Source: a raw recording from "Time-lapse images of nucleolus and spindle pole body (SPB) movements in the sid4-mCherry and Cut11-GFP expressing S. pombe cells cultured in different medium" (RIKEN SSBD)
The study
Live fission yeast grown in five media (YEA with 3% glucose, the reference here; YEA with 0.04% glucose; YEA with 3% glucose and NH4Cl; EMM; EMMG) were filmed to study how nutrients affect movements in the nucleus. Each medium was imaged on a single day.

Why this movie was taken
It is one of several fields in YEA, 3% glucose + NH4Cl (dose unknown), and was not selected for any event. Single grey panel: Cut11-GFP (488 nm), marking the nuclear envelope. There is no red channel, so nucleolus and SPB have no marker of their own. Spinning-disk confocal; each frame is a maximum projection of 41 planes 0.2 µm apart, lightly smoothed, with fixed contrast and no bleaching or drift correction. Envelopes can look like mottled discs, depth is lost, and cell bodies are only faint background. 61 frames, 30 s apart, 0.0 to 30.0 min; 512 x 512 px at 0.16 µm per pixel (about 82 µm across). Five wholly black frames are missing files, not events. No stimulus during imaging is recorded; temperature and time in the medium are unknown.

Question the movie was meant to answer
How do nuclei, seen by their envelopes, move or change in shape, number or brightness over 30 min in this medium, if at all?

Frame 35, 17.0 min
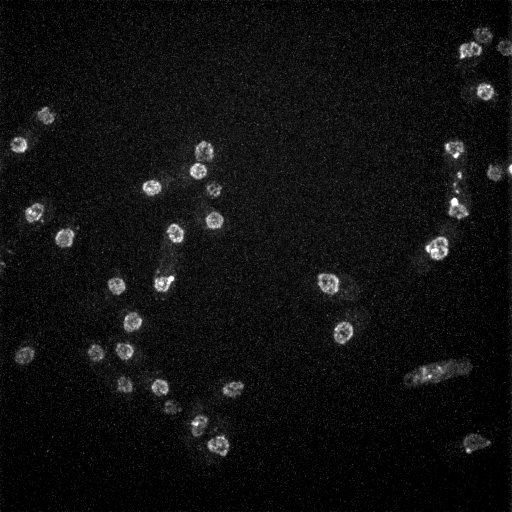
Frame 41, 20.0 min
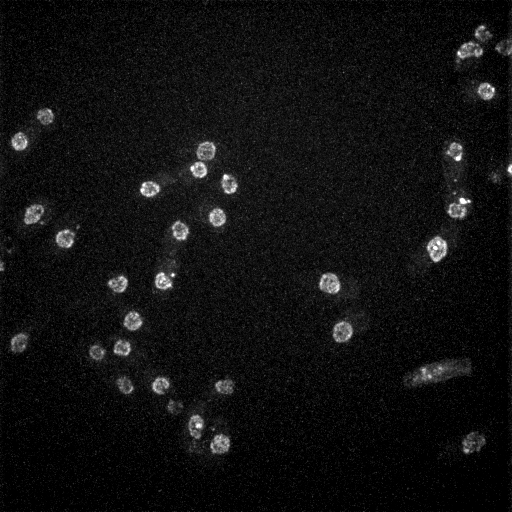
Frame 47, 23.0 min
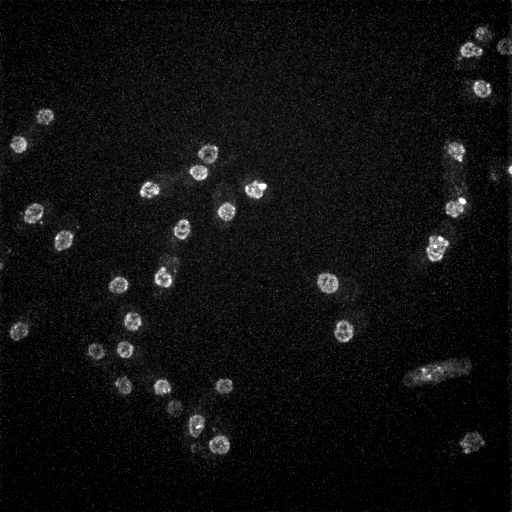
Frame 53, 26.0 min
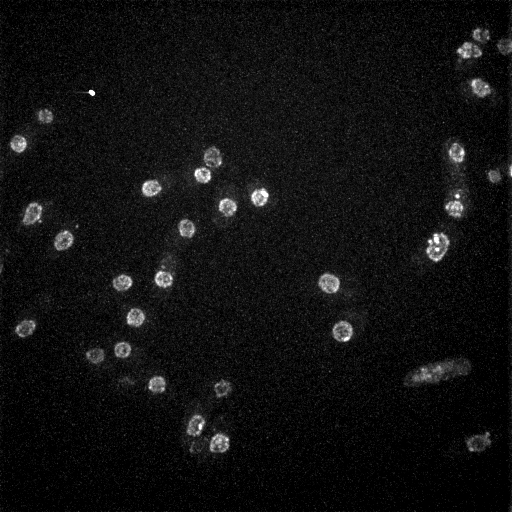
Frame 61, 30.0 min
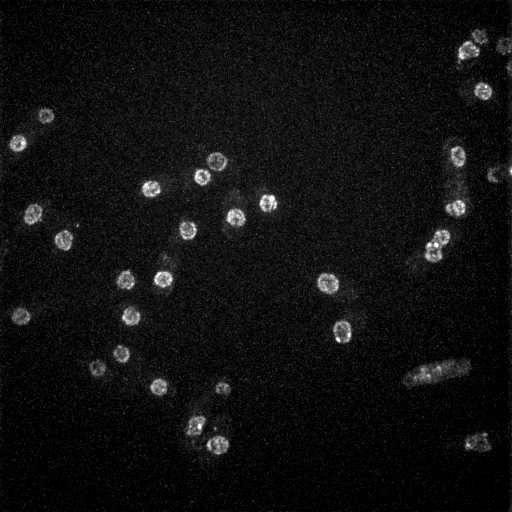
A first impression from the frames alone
Paired Cut11 foci precede nuclear pinching by about ten minutes, but the brightest signal ends at the waist and not at the lobe ends. Seen: one focus at about 17.5 min becomes two by 19.5-20.0 min. These separate to about 1.6 µm by 24.0 min and hold, more foci join by 26.0 min, and two touching lobes appear at 29.5-30.0 min with bright waist material. Established: Cut11 is recruited to mitotic spindle pole bodies (PMC5981266). Inference: early foci are probably poles and late bright material probably pore clusters or folded envelope. The first mitotic nucleus also had bright material facing its waist, so gathering at the future bridge may recur.

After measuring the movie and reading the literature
Paired spots separate before a yeast nucleus pinches
In one yeast nucleus two bright spots, probably the spindle poles, moved about 1.6 µm apart some ten minutes before the nucleus pinched, and other bright envelope material then lay at its waist, which was not the rule in ten other dividing nuclei.

Fission yeast divides its nucleus inside an intact envelope. Two spindle poles insert into it, separate, hold at a short distance, then drive the nucleus into two lobes joined by a bridge. Cut11 marks nuclear pores and, from prophase to mid-anaphase, inserted poles (PMC5981266).

The decisive tests, a pole marker and a second pore protein, cannot be run here, so both identities below are inferred.

Seen: in the target nucleus one focus at 17.5-18.5 min becomes two by 19.5 min. They separate from about 0.8 to 1.6 µm by 24 min and hold. Extra bright foci gather beside the upper one at 25-27.5 min. The lower focus then weakens and a dim focus remains in the upper lobe, while the two brightest foci lie mid-axis from 28.5 to 30 min as the nucleus pinches. The movie ends before a bridge forms.

Two persistent bright foci prove little: 19 of 27 tracks here have them. Directed separation says more. Across five movies, 4 of 159 nuclear tracks show near-monotonic separation, and all 4 later elongate. The cut was set after three movies, and the screen missed at least three dividing nuclei. Where timed, elongation followed in about 9-10 min. The pair are therefore probably spindle poles.

The waist foci are probably different material, because dimmer foci remain in or fade within the lobes. However, pole and cluster merge for about two minutes, so a pole at the waist is not excluded, and maximum projection could place surface foci there.

Several measurements go against a tidy story. The second-brightest focus falls clearly at elongation in two other nuclei but little or not in four, and in one field3 nucleus a lobe-tip spot brightens. Waist gathering is not a rule: in 8 of 10 other dividing nuclei the brightest focus was never in the middle fifth at elongation. In 2 of 10, both in plain YEA, it sometimes was, but before the pinch, and a third YEA nucleus has a bright spot beside its neck later. In this movie's first dividing cell the clump starts off-waist and later faces the bridge.

The nearest paper opened, PMC8967992, already reports Cut11-containing pores in the bridge and pore clusters sent to the bridge or the poles in mutants. What is left is one nucleus in which material near a pole appears to end at the waist before a bridge exists. Its cause, composition and dependence on medium are untested. The observation stands; it is mostly a textbook pole cycle.

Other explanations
1. A waist focus includes a pole, so the pinch is not an anaphase waist: about 15%. For: upper pole and cluster merge at frames 53-56 and identities cannot be followed through. Against: dim focus kept in the upper lobe, lower focus lost in the lower lobe.
2. The pair are wandering interphase clusters: about 8%. For: two persistent foci are common (19 of 27 tracks). Against: rho >= 0.95 separation only in 4 of 159 tracks, all later elongating.
3. Two overlapping nuclei or a non-mitotic deformation: about 5%. For: the movie ends before a bridge forms. Against: one continuous object over 61 frames, pair first.
4. Projection: surface foci from any depth can appear at the waist or near each other. It can shorten distances and could place a focus at the waist; two foci there in four consecutive frames make it less likely but it cannot be excluded. Gaussian smoothing and clipping can also merge neighbours.
5. Gathering at the waist is a general rule (first reader's suggestion): not supported as a rule. 8 of 10 other dividing nuclei have no frame with the brightest focus at the waist at elongation. For it: YEA field12 (386,412) 3 of 4 frames and (290,304) 2 of 4, both before the real pinch; and by eye a bright spot sits beside the neck of YEA field12 (84,212) at frames 15-18. In the first dividing cell of this movie the brightest spot is at axis 0.46-0.52 in frames 1-4 and faces the bridge only later. So it sometimes happens.

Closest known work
Nearest: PMC8967992 (opened at passages). Same: pores containing Cut11 lie in the fission yeast anaphase bridge midzone; pore clusters go to the bridge in nem1-delta and tts1-delta and to the spindle poles in nup132-delta. Differs: those cluster time-lapses are in mutants; here one nucleus of a tagged strain with no reported mutation (genotype otherwise unknown).
PMC5981266 (opened at the Cut11 passages), review citing West et al. 1998: Cut11 is recruited to the spindle pole body from prophase to mid-anaphase. Same: paired foci before division. Differs: no per-nucleus timing in the passages read.
PMC8129912 (opened at passages), review: pore disassembly at the bridge midzone.
Dey 2020, Expósito-Serrano 2020 and Zhang & Oliferenko 2014 are known here only as citations in PMC8967992; not opened.
Left as new: only the single-nucleus timing of a cluster near a pole and then foci at the waist before a bridge.

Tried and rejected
- First crop at wrong coordinates, redone.
- Persistent bright foci as a mark of poles: rejected, common in other nuclei.
- Separation screen as a detector of all mitoses: rejected, misses at least 3 dividing nuclei.
- My earlier statement that none of the other nuclei has bright waist material: withdrawn after a check and a second look at; it is 2 of 10 at elongation, plus one by eye later.
- My earlier general statement that foci fade at elongation: narrowed after a check.
- Red channel of YEA field12 as a pole marker: not used, a broad body that splits between the lobes.
- Medium effect: not testable, one day per medium and few timed nuclei.

